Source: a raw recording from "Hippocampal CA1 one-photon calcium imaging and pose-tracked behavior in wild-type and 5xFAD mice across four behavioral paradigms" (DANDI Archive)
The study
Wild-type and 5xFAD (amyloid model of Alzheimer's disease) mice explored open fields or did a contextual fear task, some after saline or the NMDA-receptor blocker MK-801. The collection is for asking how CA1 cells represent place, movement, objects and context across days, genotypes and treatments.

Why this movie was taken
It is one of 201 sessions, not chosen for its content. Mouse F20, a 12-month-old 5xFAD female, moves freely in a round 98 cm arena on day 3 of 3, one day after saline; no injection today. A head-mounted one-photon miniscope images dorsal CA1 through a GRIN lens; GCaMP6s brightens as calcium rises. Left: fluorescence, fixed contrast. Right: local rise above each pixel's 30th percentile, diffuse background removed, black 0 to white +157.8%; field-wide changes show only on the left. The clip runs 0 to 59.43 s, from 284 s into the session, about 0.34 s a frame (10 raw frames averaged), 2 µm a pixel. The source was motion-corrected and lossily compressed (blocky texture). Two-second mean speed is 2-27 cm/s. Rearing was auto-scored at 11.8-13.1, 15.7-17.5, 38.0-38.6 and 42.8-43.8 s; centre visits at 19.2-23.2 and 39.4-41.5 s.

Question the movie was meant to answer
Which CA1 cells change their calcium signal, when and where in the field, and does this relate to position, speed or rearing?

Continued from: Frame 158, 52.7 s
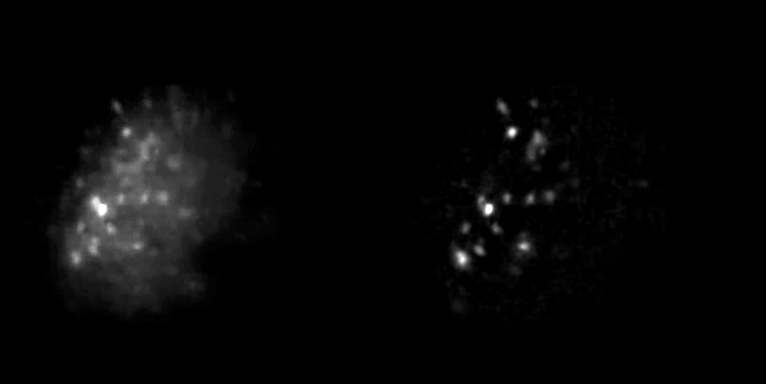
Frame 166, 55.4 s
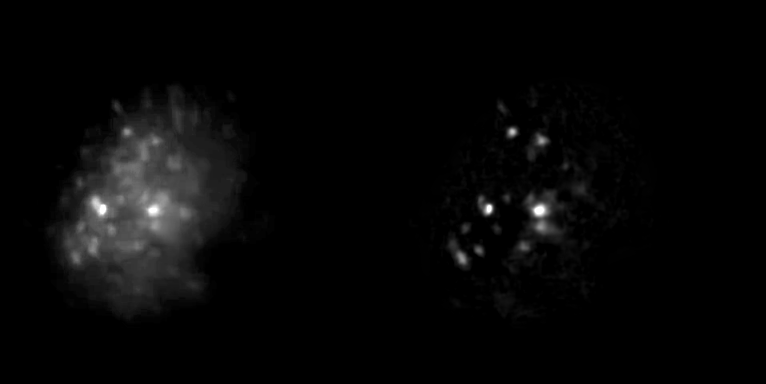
CA1 activity thins to slow calcium clearance, then a mid-field cell bursts abruptly and becomes as strong as the soma below the upper flank cell. At first only the upper field recruits: by 53.1 s a compact soma brightens at the top of the elongated upper-middle source while the lower part stays dim, favouring two cells over one cell with its process. A weaker soma to its lower right rises and fades with it.

Through 54.4 s nearly everything declines. By 55.1 s a soma just below the mid-field row jumps, reaching the top of the scale by 55.4 s, when a broader source lights up beneath it and haze surrounds both. The lower source has its own peak, so a defocused neighbour or active neuropil probably adds to scattered light; shared input could recruit both.

The row's earlier cells mostly keep fading, so this recruitment is selective. The soma below the upper flank cell remains high, probably still spiking, while the upper-left cell dims. No rear or centre visit is scored.

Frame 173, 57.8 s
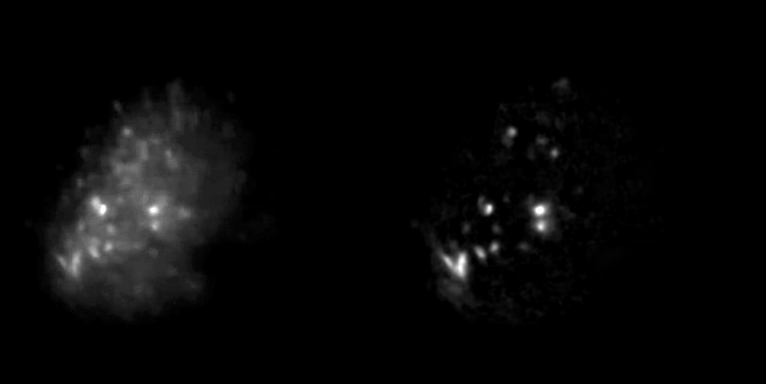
The source beneath the mid-field soma proves to be a second bursting CA1 cell, and activity then shifts to the low-left margin. It sharpens into a compact soma by 55.7 s and peaks around 56.1 s, so the earlier suggestion of a defocused neighbour or neuropil now looks unlikely. The lower cell then dims faster than the upper, favouring separate firing, perhaps started by shared input.

A faint signal beside the lower-left soma at 56.4 s becomes a strong V-shape by 57.1 s and persists through 57.8 s. Two elongated cells or dendrites, distorted near the lens edge, could produce it. Haze also spreads beyond the left margin, as with the forked signal at 7.4 s, so local tissue motion may contribute; the mid-field somata stay in place, arguing against a field-wide shift.

A small upper-middle soma rises by 56.4 s, and another right of the flank group strengthens gradually from 56.1 s. No rear or centre visit is scored.

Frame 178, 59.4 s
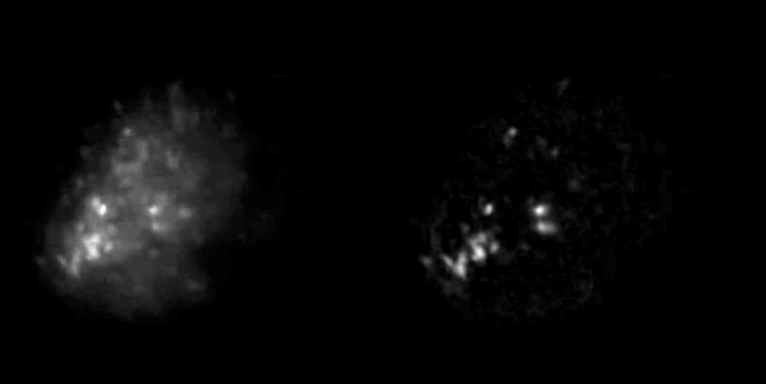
The lower flank group of CA1 cells reignites as the movie ends, while the low-left margin and mid-field cells clear calcium. One soma there strengthens slightly from 58.1 s. A faint signal just above it at 59.1 s becomes several lobes by 59.4 s, as the soma brightens and widens. Several neighbours probably burst together, as at 40.6 s. The soma immediately to the right barely changes, so recruitment is again selective. The field stays aligned to within about 1 µm and the raw view brightens locally, so motion does not explain the rise.

The V-shaped signal fades in place with its shape kept, which fits calcium clearance better than motion. The lower mid-field source extends to its right by 58.8 s as its centre dims, so a neighbour or process may have joined.

With no rear or centre visit scored, this recurrence favours shared input or local excitability over either behaviour. She is running at about 27 cm/s, against about 15 cm/s at 40.6 s. Repeated visits to a location could still explain it; testing that needs her tracked path and more passes.

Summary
CA1 pyramidal cells fire in brief bursts; calcium enters, GCaMP6s brightens, and the signal outlasts the spikes. Throughout the minute F20's active set stayed small and turned over every few seconds. Scattered cells fired at 0-12 s, then neighbours on the lower left flank at 14-16 s. Activity spread outward by 21 s, returned to the flank at 25-28 s and moved up by 33 s. A flank soma fired strongly at 35-37 s, then a dense cluster at 40-41 s. An upper-left cell was bright from 43 s, selected upper cells joined at 45 s, a neighbour of the upper flank soma dominated at 50-53 s, and mid-field cells burst around 55 s. The flank cluster reignited at 59.4 s.

The tissue between cells also brightened, most at 7.4-9.4 s (about a third, left margin first), and by about a fifth to a quarter near 26, 45 and 50 s, alongside bursts of recruitment. Selective inputs probably recruited the cells, sometimes with a broader input to neuropil or out-of-focus cells; blood-flow or focus changes cannot be excluded.

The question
Partly answered. The movie shows clearly which cells change and when: the upper-left cell at 0, 7.7 and 43-50 s, the flank groups at 15.8, 25-28, 40.6 and 59.4 s, the upper-field set at 45-48 s, and the mid-field pair at 55-59 s. Compact changes concentrate on the left flank and upper middle; the right side stays mostly quiet, though it is also dim and may be poorly focused or labelled.

Rearing is not a consistent trigger: the second rear met a flank surge whose first recruits preceded it, the first brought no such group, and flank events also came without rears. The two centre visits differed. Recruitment did not rise with speed: the four busiest 2 s bins came at 2-13 cm/s, and the overall trend was weakly negative (rank correlation -0.34 over 30 bins, p about 0.06). Position cannot be judged without her tracked path and more passes.

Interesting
1. The tissue-wide brightening at 7.4-9.4 s reached the right side about a second after the left margin, just after she sped up and reached the wall, and fell by half in about 3 s, like the cells. F20 showed rises of 18-27% the day before, whereas two other mice, one 5xFAD and one wild-type, stayed at or below about 11%. A broad input to CA1 neuropil is one guess. The event is sure, its cause is not. Compare field brightness with speed and a calcium-insensitive reference.

2. The flank cluster at 59.4 s overlaps the 40.6 s site, and the 15.8 s group shares part of it. Recurrence is fairly sure, its cause unknown. Neighbours rising together is not special to amyloid here: correlations between sources 12-30 µm apart were about as strong in a wild-type mouse, and scattered light adds to them. With sharper two-photon imaging, neighbouring place cells were no more alike than distant ones (PMC12933062). Extract demixed traces and register plaques.

3. The upper-left cell stays near the top of the scale for over seven seconds from 43.3 s, and cells here typically take about 3 s to fall by half. Continued spiking, indicator load or impaired clearance could do this. Decays were similar in a wild-type mouse (2.7 s) and faster in another 5xFAD mouse (1.0 s), so slow decay does not simply follow genotype. Compare decay times across more mice, ideally with simultaneous electrophysiology.

4. Seven of the fourteen sources raised at 0 s are raised again at 48.0 s. This looks like a returning assembly, but overlap this large is common when each source's timing is shuffled, so confidence is low. Test co-activity against tracked position.

